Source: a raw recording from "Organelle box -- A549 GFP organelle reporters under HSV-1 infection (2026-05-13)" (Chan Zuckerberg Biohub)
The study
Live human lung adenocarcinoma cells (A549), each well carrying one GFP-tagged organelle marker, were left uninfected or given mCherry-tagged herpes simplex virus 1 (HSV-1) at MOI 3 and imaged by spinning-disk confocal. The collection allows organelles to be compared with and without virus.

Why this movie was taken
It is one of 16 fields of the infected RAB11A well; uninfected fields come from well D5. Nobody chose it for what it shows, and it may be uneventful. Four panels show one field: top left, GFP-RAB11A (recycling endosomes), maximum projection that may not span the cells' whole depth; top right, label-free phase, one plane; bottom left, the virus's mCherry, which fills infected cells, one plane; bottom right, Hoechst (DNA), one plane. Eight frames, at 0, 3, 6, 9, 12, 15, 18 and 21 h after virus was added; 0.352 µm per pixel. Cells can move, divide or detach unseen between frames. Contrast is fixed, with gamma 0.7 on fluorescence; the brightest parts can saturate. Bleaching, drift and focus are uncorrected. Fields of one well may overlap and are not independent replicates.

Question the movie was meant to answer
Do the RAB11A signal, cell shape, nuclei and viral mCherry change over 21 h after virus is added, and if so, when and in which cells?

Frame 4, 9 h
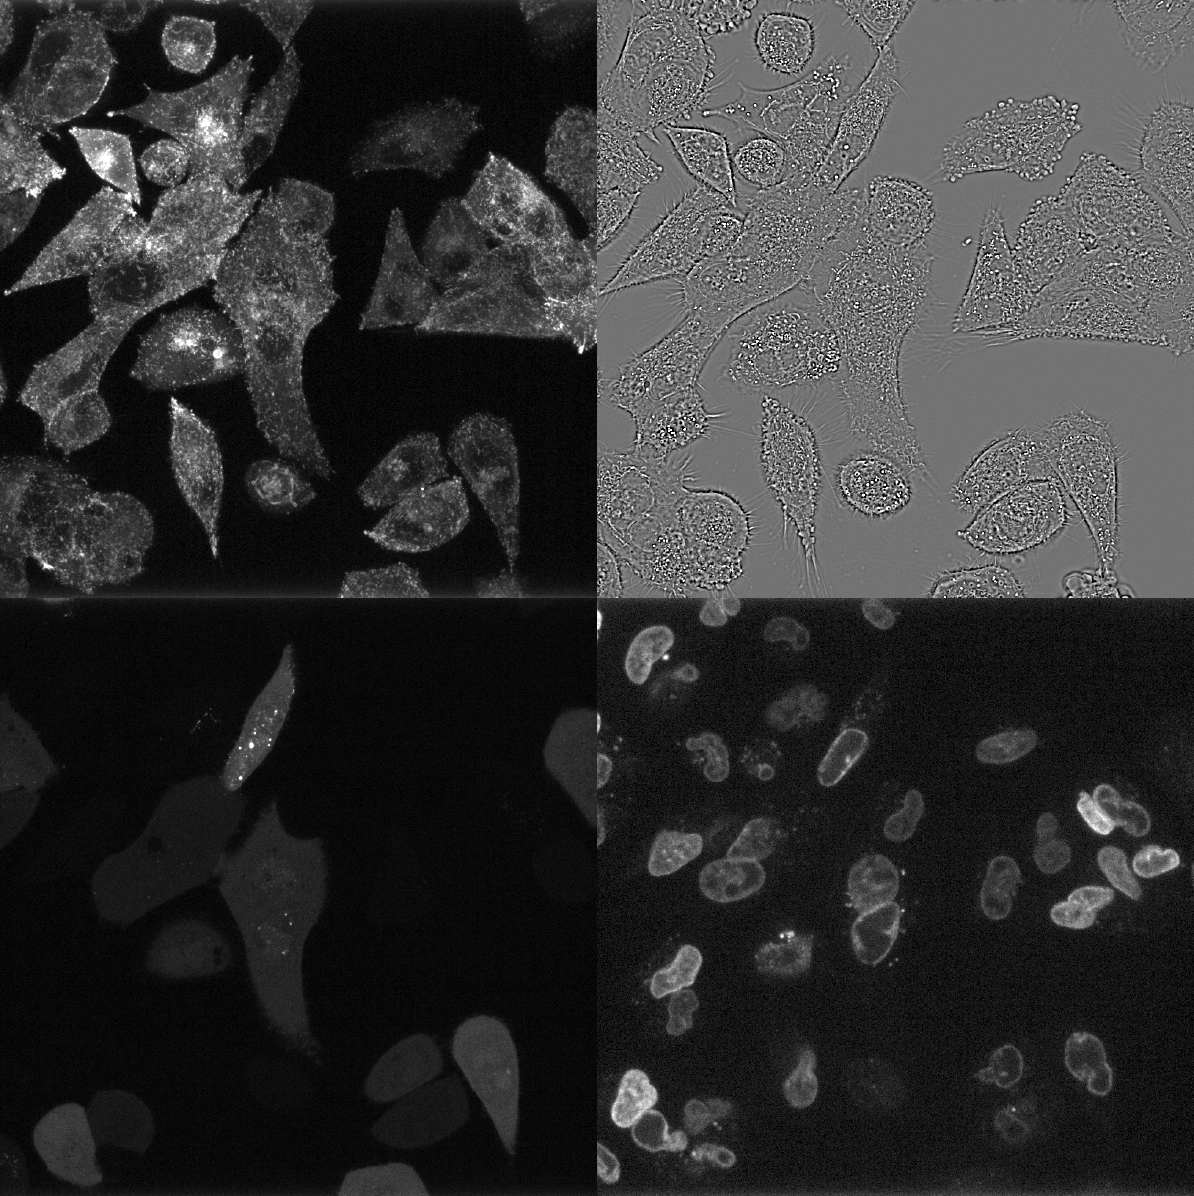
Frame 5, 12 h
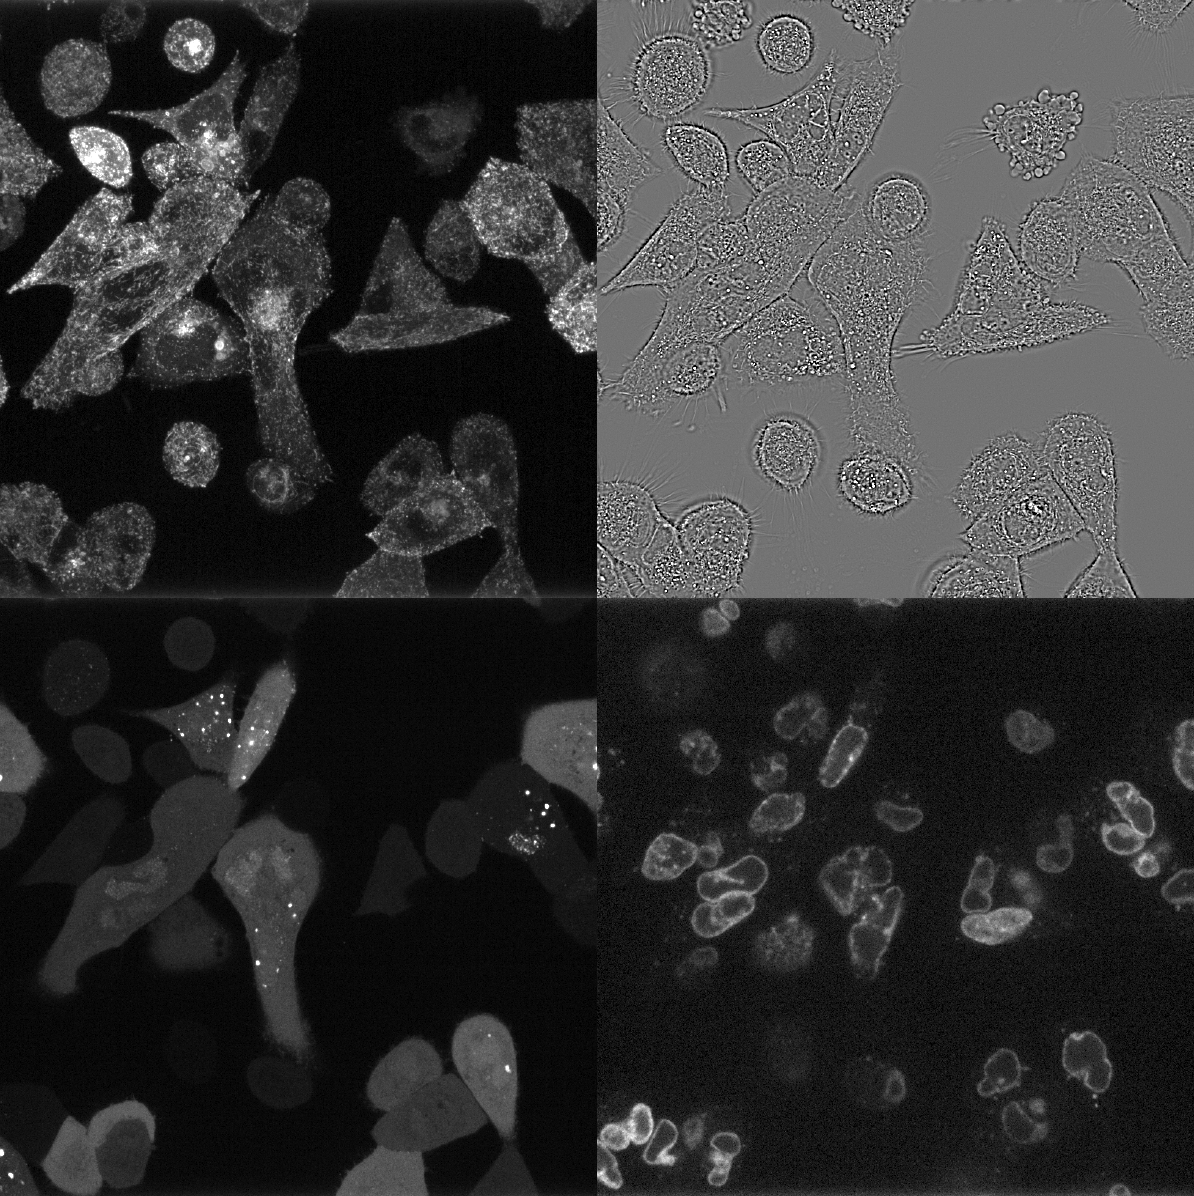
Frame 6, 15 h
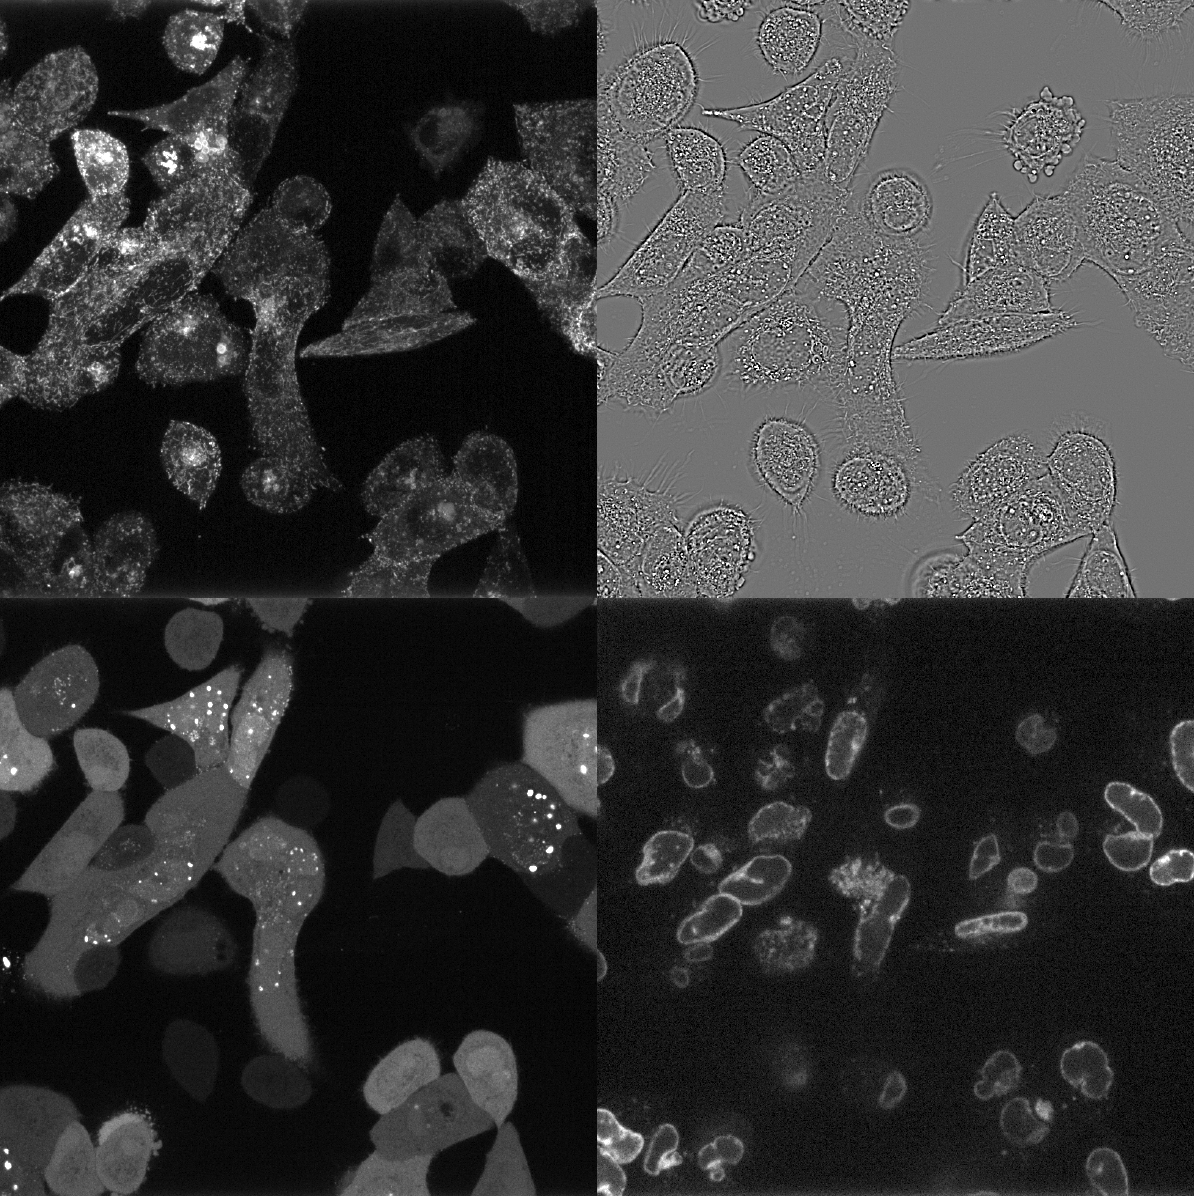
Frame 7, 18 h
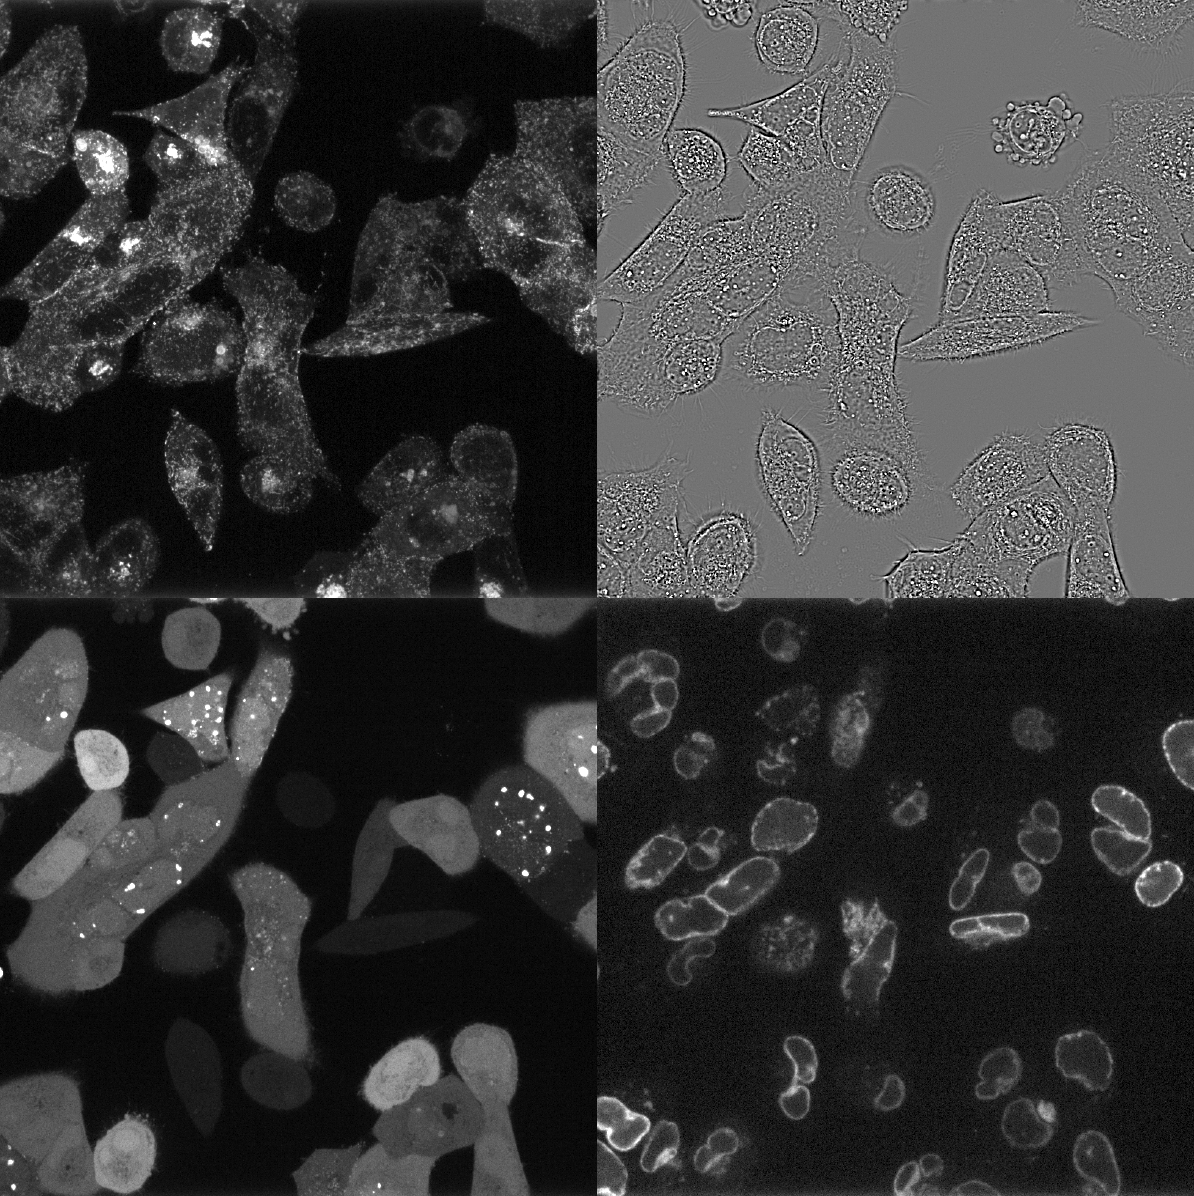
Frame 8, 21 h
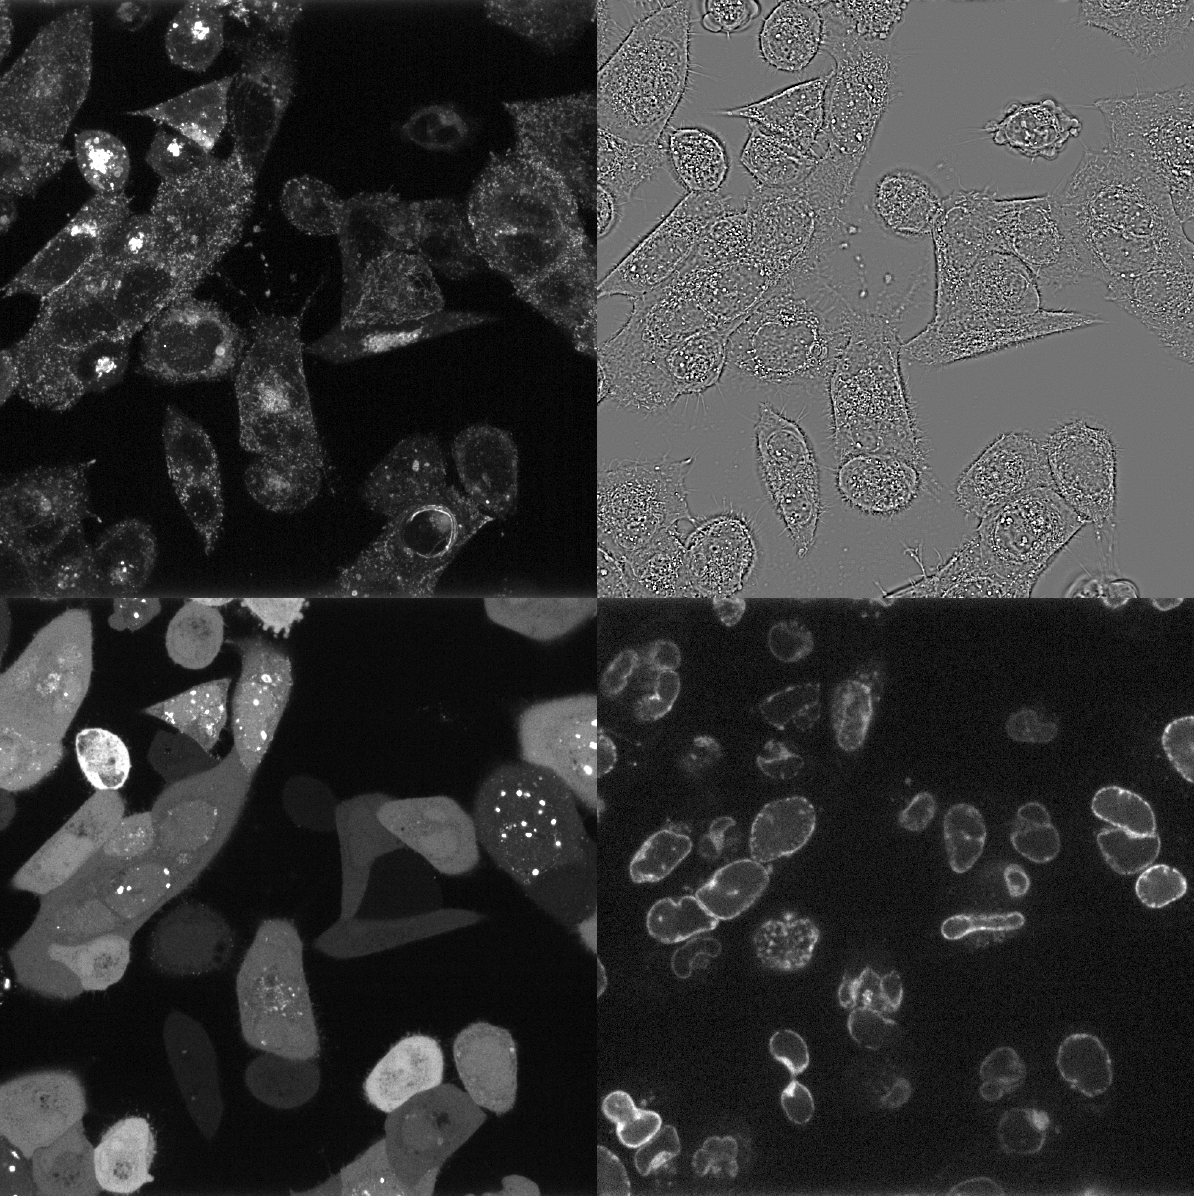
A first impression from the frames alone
RAB11A arrays collapse into one compact bar as a late-infected spindle reaches its neighbour's mCherry level. Frames: the spindle keeps fine linear RAB11A arrays from 12 to 18 h. Its first faint mCherry appears at 18 h, nearly threefold below the slender cell. By 21 h their mCherry nearly matches, the two look continuous, and the spindle's RAB11A is one elongated bright cluster while the rest of the cell dims. Inference: cytoplasmic mixing by fusion could deliver viral factors abruptly and reorganise recycling membranes. Matched expression and a separate retraction-driven collapse would look similar.

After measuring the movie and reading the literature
Late-infected cell gathers recycling endosomes; fusion not supported
In one late-infected cell, recycling endosomes gathered beside the nucleus within three hours as viral protein rose, but its brighter neighbour did not dim as full mixing would predict, and similar gathering was seen in one infected cell that touched no other at the end.

What cannot be tested comes first: fusion needs photoactivation, a membrane dye or short intervals, and none exists here. The evidence is one pair of cells, seen every 3 h, with mCherry in one plane.

In that pair, the bar is real. The spindle's RAB11A signal, drawn out in lines at 12 to 15 h and coarser by 18 h, lay in a 21 µm bar along the nucleus at 21 h. The brightest tenth of pixels went from 24% to 35% of GFP and the median pixel from 35 to 16, while total GFP fell 17% and nothing saturated. A maximum projection can brighten stacked membranes, but would not alone empty the rest of a cell whose outline did not shrink; thickness was not measured.

Fusion is not supported. Full mixing should even out the two cells. At 21 h the spindle was at 0.64 of its neighbour, a step from about 28 to 21 remained at the contact, and the neighbour's mean rose from 22.8 to 26.8, the same with smaller outlines. Its total also rose, but so did its outline. New synthesis could hide a small transfer, so a narrow or recent bridge stays open. The spindle's rise needs no donor: the slender cell made nearly the same jump in an earlier interval, and cells in other fields rose as fast.

Does gathering need a partner? One cell says no: C5_5 (100,343), a separate object at 21 h, had CV 1.64. Clustering rose in 8 of 8 tracked infected cells, reaching CV 1.0 in 7, but these were chosen for visible clusters and several touch neighbours. The unselected test went against a general rule: 1 of 6 isolated cells reached CV 1.0 at 21 h, and CV did not follow mCherry. The slender cell itself, positive from 12 h, stayed at 0.80. Patch counts rose in 4 of 4 infected fields and not in 2 of 2 uninfected ones, though one of these had tight spots from the start. All infected fields share one well.

I infer late viral expression in the spindle, with gathering that happens in some infected cells; its cause is untested. The nearest paper opened, PMC7948757, shows Rab4a endosomes clustering beside the nucleus in HSV-1-infected fibroblasts. What is left is a RAB11A and A549 extension. PMC5671993 shows onset varying by over 3 h, but with most onsets far earlier than 18 h, so it does not explain this delay. I found no print report in seven searches, which does not show absence. The record has no paper.

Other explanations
Fusion with full cytoplasmic mixing: for, end contact and converging mCherry. Against, a 25% step at the contact, unequal means (17 against 27), no donor dimming; new synthesis could mask transfer. Dispersed GFP also differs (25th percentile 6.2 in the slender cell, 12.0-12.1 in the spindle tips), weak because RAB11A is partly membrane-bound. About 5%. The decisive tests (photoactivation, membrane dye, short intervals, fusion-blocked virus) cannot be run here.
Narrow or very recent bridge with slow exchange: not excluded by 3 h sampling. About 5%.
Retraction or shape-driven collapse: outline area did not shrink, but thickness was not measured. About 4%.
Projection, focus or bleaching artefact: about 1%; total GFP stayed within 17%, no saturation, and the neighbouring middle cell kept filaments in the same frame.
Spread of virus from the slender cell instead of late inoculum: fits the best explanation, not separable.

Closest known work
Nearest: PMC7948757 (opened passages), HSV-1 reporter virus in HFF cells. Same: Rab4a endosomes move from dispersed to a juxtanuclear cluster as late viral expression begins; the Golgi compacts; microtubules clear and bundle. Differs: Rab4a/EEA1, not RAB11A; fibroblasts, not A549; re-dispersal at the latest stage. Left as new: RAB11A clustering in some infected A549 cells, a marker and cell-line extension.
PMC9262197 (opened passages): juxtanuclear vesicles increase in HSV-1-infected U2OS cells; no RAB11A passage seen.
PMC8262985 (opened passages): HSV-1 envelopment uses recycling endosomes and needs Rab11; no RAB11A time course in the passages read.
PMC4810254 (opened passages): review implicating the Rab11 compartment in HSV-1 envelopment.
PMC5671993 (opened passages): fluorescence onset differs by over 3 h between cells at MOI 5; mostly 100-300 min after shift, so an 18 h onset is much later than its range.
PMC10892784 (not opened; search entry only): HSV-1 cell-cell fusion by strain.

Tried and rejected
'Ordinary course of infection in isolated cells', as I first wrote, was too wide: unselected isolated cells gave 1 of 6 with CV of 1.0 or more at 21 h, and 0 of 6, 1 of 4 and 0 of 2 mCherry-positive objects at 18, 15 and 12 h. My C5_0 (340,140), C5_9 (130,240) and main round cells are joined to neighbours or excluded by the edge rule at 21 h, so are not independent of contact. Disc CVs run higher than whole-object CVs: C5_9 (195,465) is 1.09 by disc, 0.89 by object. The 9 h disc for the main lens cell lay on a different area and is ignored.
Automatic patch count: found the spindle bar (613 px), so it detects a visible case. Infected fields went from 0, 0, 3, 0 patches at 0 h to 16, 5, 11, 12 at 21 h; controls 0 and 6 to 2 and 0. It also marks edges, and its size floor misses small tight spots still visible in D5_6.
Uninfected 28 px discs: CV of 1.0 or more in 0 of 52 and 0 of 53 at 0 h, 1 of 80 and 1 of 80 at 21 h; not cell outlines, so only a rough null.
The slender total (69k to 118k) is weaker than its mean, because its outline grew from 3001 to 4473 px. Phase profile at the contact was unreadable.

